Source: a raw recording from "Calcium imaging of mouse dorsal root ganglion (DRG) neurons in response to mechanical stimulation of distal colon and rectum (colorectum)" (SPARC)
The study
The authors remove the mouse colorectum with its spinal nerves and attached T12 to S1 DRGs, keep them in warm Krebs solution, and image one whole ganglion while stimulating the colorectum by distension, mucosal shear (fluid flow) or chemicals. The aim is to characterise the mechanical and chemical sensitivity of colorectal sensory neurons and map where they lie.

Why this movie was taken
It is one of many recordings across ganglia, stimuli and apparent focal layers ('lyr1' here), not chosen for what it shows. T12 ganglion, female, 14.8 weeks, saline group. VGLUT2 sensory neurons express GCaMP6f (brighter when calcium rises); only a small share of a ganglion's neurons serve the colon. The stimulus, read from the file name, is probably stepped distension (15 to 60 mmHg); onset times are not recorded. Widefield. Top: fluorescence, reduced in size. Bottom: same field, aligned, each spot's rise over baseline relative to its surroundings (black none, white 4%), lightly smoothed; it hides whole-field changes, and movement, focus shifts or debris can light it up. 175 frames, 0 to 34.8 s, one in 12 kept, so brief events may be missed. Scale unknown.

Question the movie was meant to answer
Do any neurons in this ganglion change their calcium signal during the recording and, if so, which and when?

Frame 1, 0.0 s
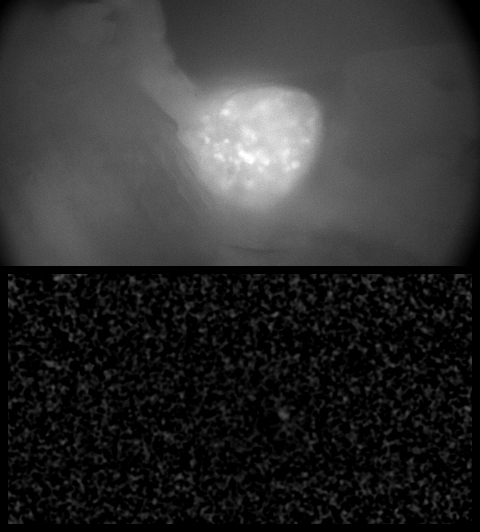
The tissue is a T12 dorsal root ganglion, a rounded cluster of sensory cell bodies still joined to a nerve trunk that leaves toward the upper left. Each neuron sends one axon branch to peripheral tissue and another toward the spinal cord. In colonic afferents, stretch of the gut wall opens mechanosensitive channels at the endings. Spikes then travel to the ganglion and, on invading the soma, open voltage-gated calcium channels, so GCaMP6f brightens there and fades over roughly a second as calcium is cleared. The experiment probably asks which somata respond to stepped distension. Few should, because most T12 neurons serve skin, muscle or other viscera.

At the start the ganglion is largely quiet. A clustered subset of somata, mostly in its middle and lower part, stands out above diffuse fluorescence from out-of-focus cells, but steady brightness can reflect more indicator, higher resting calcium or better focus, and does not by itself mean firing. The map of rise over baseline shows no clear responder. One faint, soma-sized spot in the right-central ganglion slightly exceeds the noise; it could be a neuron with mildly raised calcium, perhaps left from earlier spiking, or slight movement. Whether it recurs in place will help decide.

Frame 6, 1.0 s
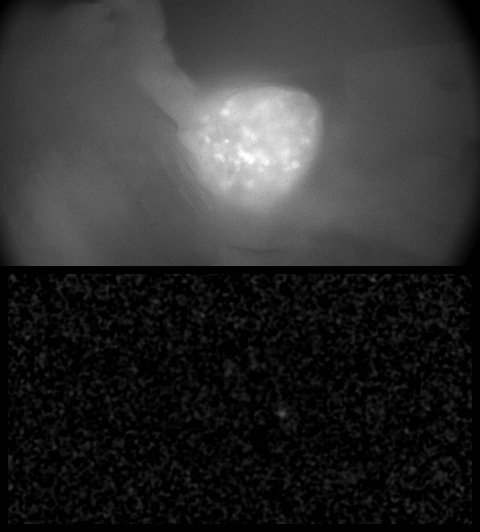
The ganglion stays quiet over this first second, with no soma starting a clear calcium transient. The faint right-central spot recurs in the same place throughout, at about 1%, so random noise is now unlikely. It neither climbs nor clearly fades. The tail of one brief burst should have shrunk noticeably in this time as the neuron pumped calcium out, so leftover calcium from earlier spiking looks less likely, unless clearance is slow. The neuron could be holding calcium up with low, ongoing firing. Sideways movement is a poor explanation, because the ganglion barely moves in this second. However, a weak, diffuse region a little way off is darker than usual, so a slight focus or tilt change remains possible and I would not call the cell active yet.

A second patch near the upper-left bright soma rises faintly at about 0.6 s and weakens again. It is too small and diffuse to be a convincing response. Nothing here suggests recruitment of colonic afferents; either distension has not begun or it is not driving the neurons in focus.

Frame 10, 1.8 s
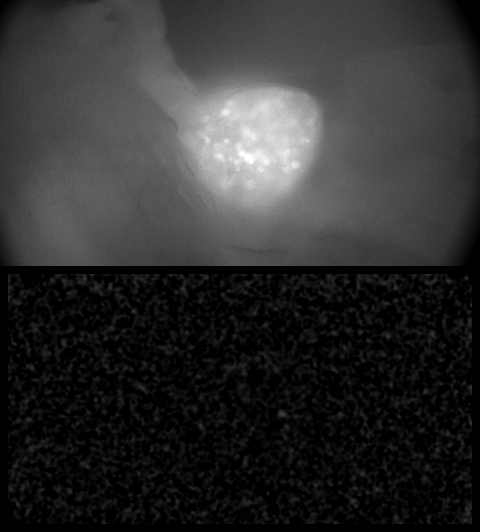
No neuron starts a clear calcium transient, and the one candidate, the right-central spot, now begins to weaken. It holds at about 1.1% up to 1.4 s, then loses roughly a third of that by 1.8 s without first rising, and is still faintly present. If it is a real soma, the simplest reading is that low, ongoing firing slowed or stopped, so pumps and exchangers cleared calcium faster than it entered. A fall that starts this promptly weakens the idea of steadily held calcium.

Sideways movement does not explain it well, since the ganglion keeps its position over the same interval. A small focus change, or something drifting above the cell, could still remove an apparent rise in this way, and without a captured onset the signal is not proof of firing. The patch near the upper-left bright soma stays weak and diffuse, so it was probably not a response. There is still no sign of colonic afferents being recruited.

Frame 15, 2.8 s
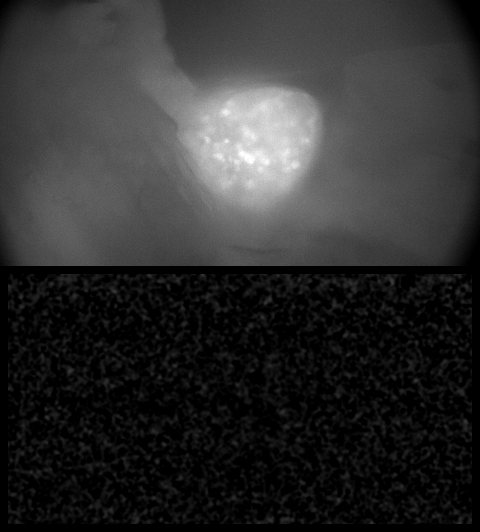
The ganglion settles towards quiet: no soma starts a calcium transient, and the only candidate, the right-central spot, keeps losing signal. It falls from about 0.8% at 1.8 s to about 0.5% by 2.8 s, at which point it is hard to see by eye but has not clearly returned to its surroundings. If it is a neuron, this slow tail, roughly a halving in a little over a second since 1.4 s, fits a soma clearing calcium after low firing slowed, since somata have a large volume to empty relative to their membrane. A gradual focus change would look much the same, and with no rise seen, I cannot choose between them.

The bright somata in the middle and lower ganglion keep their steady fluorescence without rising locally, which supports reading it as indicator level or focus rather than new spiking. There is no sign of distension-driven recruitment yet. This stretch probably shows the resting state, although the stimulus could already be on without exciting the neurons in focus.

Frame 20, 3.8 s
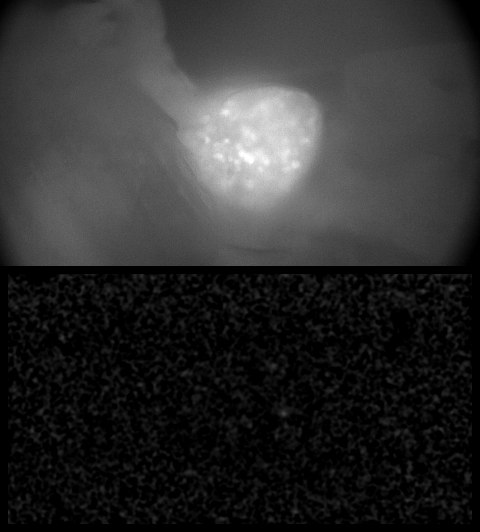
The right-central candidate stops fading and strengthens slightly. It goes from about 0.5% at 2.8 s to about 0.7% at 3.8 s, in the same place, so whatever raises it has not ended. The gain is close to the noise and far below the 4% ceiling.

If this is a neuron, the simplest reading is sparse, repeated spikes that hold calcium a little above rest, because one strong burst would usually lift GCaMP6f within one or two frames. A cell slightly out of focus could look this weak because haze from its neighbours dilutes its signal.

The ganglion stays in place over this interval, so sideways movement is an unlikely cause, though a slight focus change is not excluded. A second, fainter patch in the upper ganglion is too close to the noise to count. No other soma clearly joins in, so distension-driven recruitment remains unproven.

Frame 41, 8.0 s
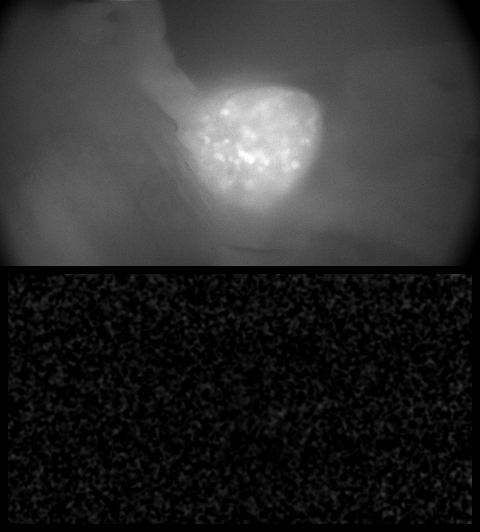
The right-central candidate finishes one slow decline and then rises weakly once more, while the rest of the ganglion stays at rest. Its signal is about 0.8% at 4.2 s, fades over roughly a second, and is indistinguishable from its surroundings by 5.8 to 6.6 s. From 7.0 s it returns to the same place at about 0.7%, and it is broader and already weakening at 8.0 s.

A soma clearing a small calcium load and then firing a few more spikes would behave this way, whereas accumulation from sustained sparse spiking now looks less likely. The ganglion hardly moves sideways, so displacement of a bright cell does not account for it. The rises are so weak and diffuse that a slight focus change or something drifting above the cell remains possible.

A faint, elongated flicker appears in the lower-left ganglion for about one frame at 4.6 s, with a dark edge beside it, so a thin structure there probably moved briefly; it does not look like a soma. The bright somata keep their resting fluorescence. Either distension has not begun, or it is not driving detectable firing in the neurons in focus.

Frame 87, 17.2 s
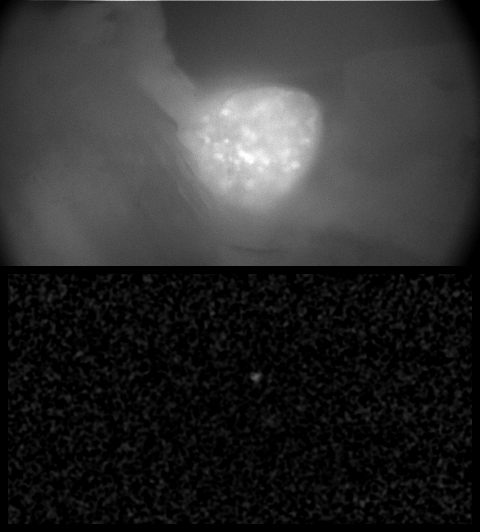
One neuron in the upper-central ganglion is now probably raising its calcium, the first convincing candidate responder in this recording. It lies apart from the right-central candidate, which sinks back to rest by about 12 s. A soma-sized spot creeps up slightly from about 10 s, rises distinctly at 11.4 s and stands almost 2% above its earlier fluorescence by 12.2 s. It sags to a little over 1% around 13.4 to 14.0 s, then climbs again and holds at about 2% from 15 to 17.2 s.

A single burst should have begun fading for good within this time, so the sustained rise suggests repeated spikes, with calcium entering the soma faster than it is cleared, perhaps after a short lull in firing. The true change in the cell may be larger, because haze from out-of-focus tissue dilutes it.

A brief elongated streak with a dark edge crosses the lower-left ganglion at 11.0 to 11.2 s, where one flickered at 4.6 s, so a thin structure there probably moves briefly and repeatedly. It only just precedes the neuron's rise, but it lies elsewhere and the ganglion as a whole does not shift. The responding spot has no dark partner and other somata stay steady, which argues against rocking or a general focus change. A slowly adapting colonic afferent under held distension would behave this way, but spontaneous firing would too, since stimulus onset is unknown. No other soma joins in, consistent with sparse colonic innervation from T12.

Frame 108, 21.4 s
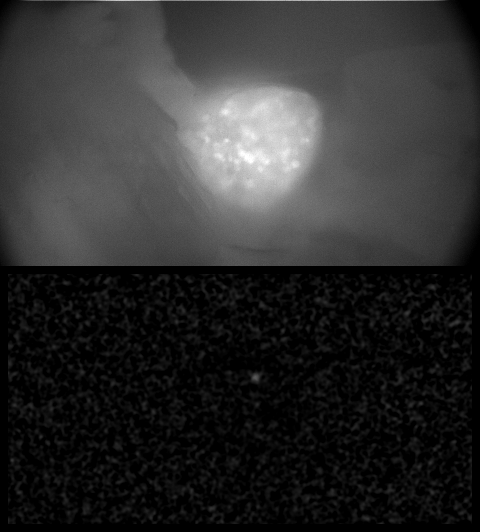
The upper-central neuron probably holds its calcium at a plateau instead of continuing to climb. Its soma-sized spot stays in place in every frame from 17.2 to 21.4 s, about 2% above its earlier fluorescence, with only small flicker and no clear step up or down.

With the signal present for about 10 s since 11.4 s, a single burst is unlikely unless this soma clears calcium unusually slowly. The simplest reading is steady, repeated spiking, with entry through voltage-gated channels matched by pumping and mitochondrial uptake. Individual spikes would merge into such a plateau.

The elongated streak in the lower-left ganglion flashes again at 17.6 s, about 6.5 s after the last one, and this time the whole ganglion shifts slightly. Something mechanical, perhaps fluid flow or residual gut movement, probably nudges the tissue at intervals. The neuron's signal does not jump with it, so this motion is not what holds the signal up.

A slowly adapting afferent under constant stretch would fit, as would ongoing spontaneous firing. Nothing here resembles a stepwise increase with rising pressure. The right-central candidate stays in the noise and no other soma joins, so any response is still confined to one neuron.

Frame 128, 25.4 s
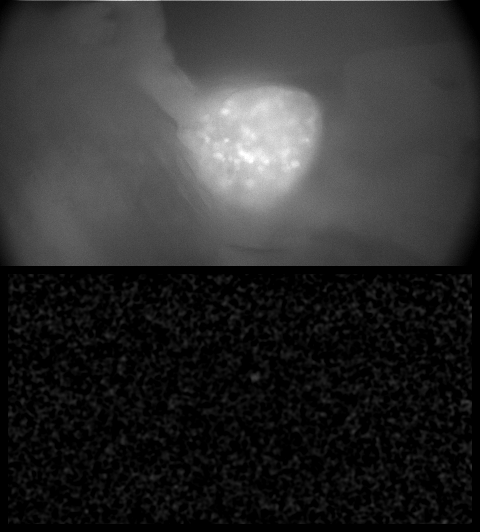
The upper-central neuron probably keeps its calcium raised. Its spot stays near the plateau to 24.8 s, dips by roughly a quarter for about half a second at 25.0 to 25.4 s, and remains clearly above the noise in the same place. A complete stop in firing should produce a continuing fall as the soma clears calcium, so a dip this brief and shallow is weak evidence for a lower spike rate and could be frame-to-frame noise.

It also follows a mechanical event. The elongated streak in the lower-left ganglion flashes again at 24.0 s, about 6.4 s after the previous one, and by 24.2 s the whole ganglion has shifted by a small fraction of a soma's width and stays displaced. The streak has a dark edge, is not soma-shaped and leaves no decay tail, so it is brief movement of a thin structure rather than a neuron firing. Its return to one site makes drifting debris less likely, though what the structure is, and what pushes it, cannot be told from here.

The neuron's signal survives this shift largely unchanged, which weakens movement as its cause. No other soma joins, and nothing indicates recruitment by a further pressure step.

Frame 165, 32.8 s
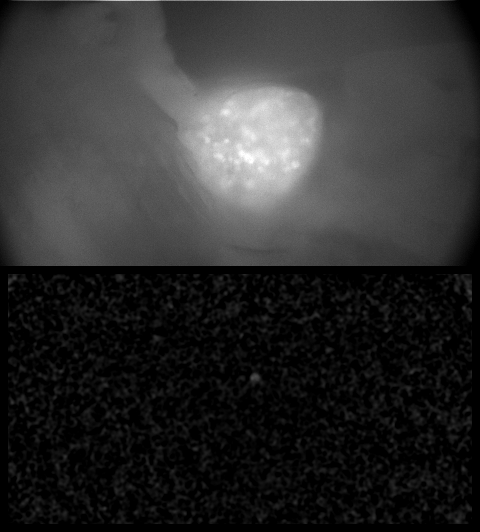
The upper-central neuron probably still holds its calcium up. Its spot recovers by 25.6 s and stays at about 1.8 to 2% above its earlier fluorescence through 32.8 s, so the dip around 25.2 s was not the start of a decay.

The ganglion remains slightly displaced from its earlier position until about 29.0 s and then moves back within a few frames. The neuron's signal stays with the cell during both the displacement and the return. It is weakest at 29.2 to 29.4 s, as the tissue settles, and briefly sharper at 29.8 to 30.0 s. Those changes are close to the flicker between frames and coincide with movement, so I would not call them a lull and a new burst.

A signal lasting over 21 s fits sustained repeated spiking, from held distension or spontaneous activity, or a soma with unusually slow clearance. Its persistence in a cell that moves, while neighbouring somata stay level, makes focus drift and uneven bleaching poor explanations. No second soma joins, so there is still no sign of wider recruitment of afferents.

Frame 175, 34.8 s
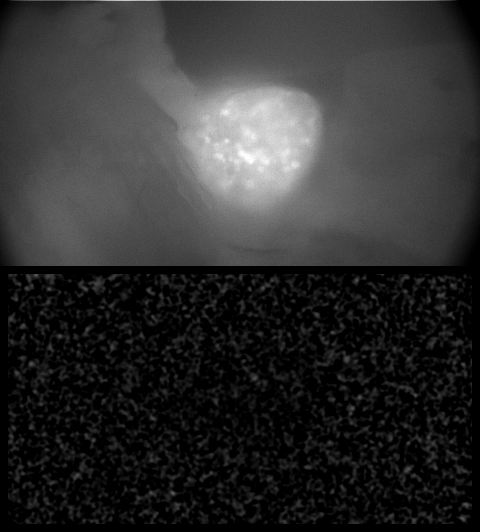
The upper-central neuron probably keeps its calcium raised to the end of the recording. Its soma-sized spot persists in place from 32.8 to 34.4 s, about 2% above its pre-rise fluorescence and without a clear step up or down, as repeated spiking balanced by clearance would give. At 34.8 s noise rises across the whole field of the map, including outside the ganglion, but the cell's own fluorescence is still about 1.7% up, so it has not fallen silent.

Overall, one soma is a convincing candidate responder, rising sharply from about 11.4 s and staying up for at least 23 s. The right-central candidate fluctuated by only about 1% in the first 10 s and never became convincing. A slowly adapting colonic afferent under held distension would fit, but so would spontaneous firing or slow calcium clearance, and no decay was captured to help decide. With no second soma joining and no repeated upward steps, the movie does not show graded recruitment by pressure, though brief transients may have been missed.

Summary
In this T12 ganglion, sensory somata report their firing through calcium. Spikes arriving from peripheral endings open voltage-gated channels in the soma, GCaMP6f brightens, and pumps then clear the calcium. For about the first 10 s no neuron made a convincing transient. A right-central spot stood about 1% up at the start, declined unevenly to its surroundings by about 5 to 6 s, and rose weakly again from 7.0 s before fading by about 12 s. The ganglion barely moved then, so sideways movement does not explain it, but a focus change could.

One upper-central soma then brightened. It crept up from about 10 s, rose sharply at 11.4 s to almost 2% by 12.2 s, sagged around 13.4 to 14 s, and held near 2% from 15 s to the end, at least 23 s in all. Calcium entry probably matched clearance, as repeated spiking would produce. The signal stayed with the cell while the ganglion was slightly displaced from 24.2 to 29.0 s, and other somata stayed level, which argues against movement, focus drift or bleaching. No second soma joined the plateau.

A thin structure in the lower-left ganglion flickered at 4.6, 11.0, 17.6 and 24.0 s. Each flicker paired a bright and a dark edge, so it was brief movement rather than firing.

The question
Largely answered. One neuron, in the upper-central ganglion, very probably raises its calcium from about 11.4 s and keeps it up through 34.8 s; the spot is absent at 8.0 s and clear by 17.2 s. In a shear-flow recording of the same ganglion and focal layer, the same site starts raised, falls over roughly 15 s and rises briefly again near 26 s, so this soma's signal can decay and is probably a living cell's calcium. The right-central spot, seen at 0.0 s and much weaker by 2.8 s, remains an unproven, weak candidate.

The movie does not show whether distension caused the rise, because onset is unrecorded, nor does it establish graded pressure coding. Brief, weak or out-of-focus responses could have been missed.

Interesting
The soma's elevation barely declines over 23 s. A related lumbosacral preparation used four 5 s pressure steps, 20 s in all, and colorectal afferents at threshold fire only a few spikes to a stimulus lasting seconds (PMC6513768). If the same steps were used here, the plateau outlasts the whole series, which favours ongoing firing, slow clearance or a lasting after-response over simple pressure following. The slow fall of the same cell in the shear recording also suggests it fluctuates under more than one condition. I am confident in the plateau, but not its cause. Recording pressure and soma spikes together through stimulus offset would separate these.

The rise may come in two stages, with a sag near 13.4 to 14 s between them. Firing could have paused and resumed, perhaps with a pressure step, but noise may contribute; confidence is low. Full-rate traces aligned to pressure and repeated trials would test it.

The last two flickers, at 17.6 and 24.0 s, came with small shifts of the whole ganglion, and all four were about 6.5 s apart. A pump, fluid flow or residual gut movement could drive them; the source is a guess. The flicker at 11.0 s just precedes the neuron's rise, probably by coincidence, since later ones left its signal largely unchanged.

The responder is not among the brightest resting somata, and the map's baseline includes active frames, so the map shows only about 1.2% of a rise near 2%. Dim rest could reflect low resting calcium, little indicator or depth. A calcium-insensitive reference label and colonic retrograde tracing would test expression and target.

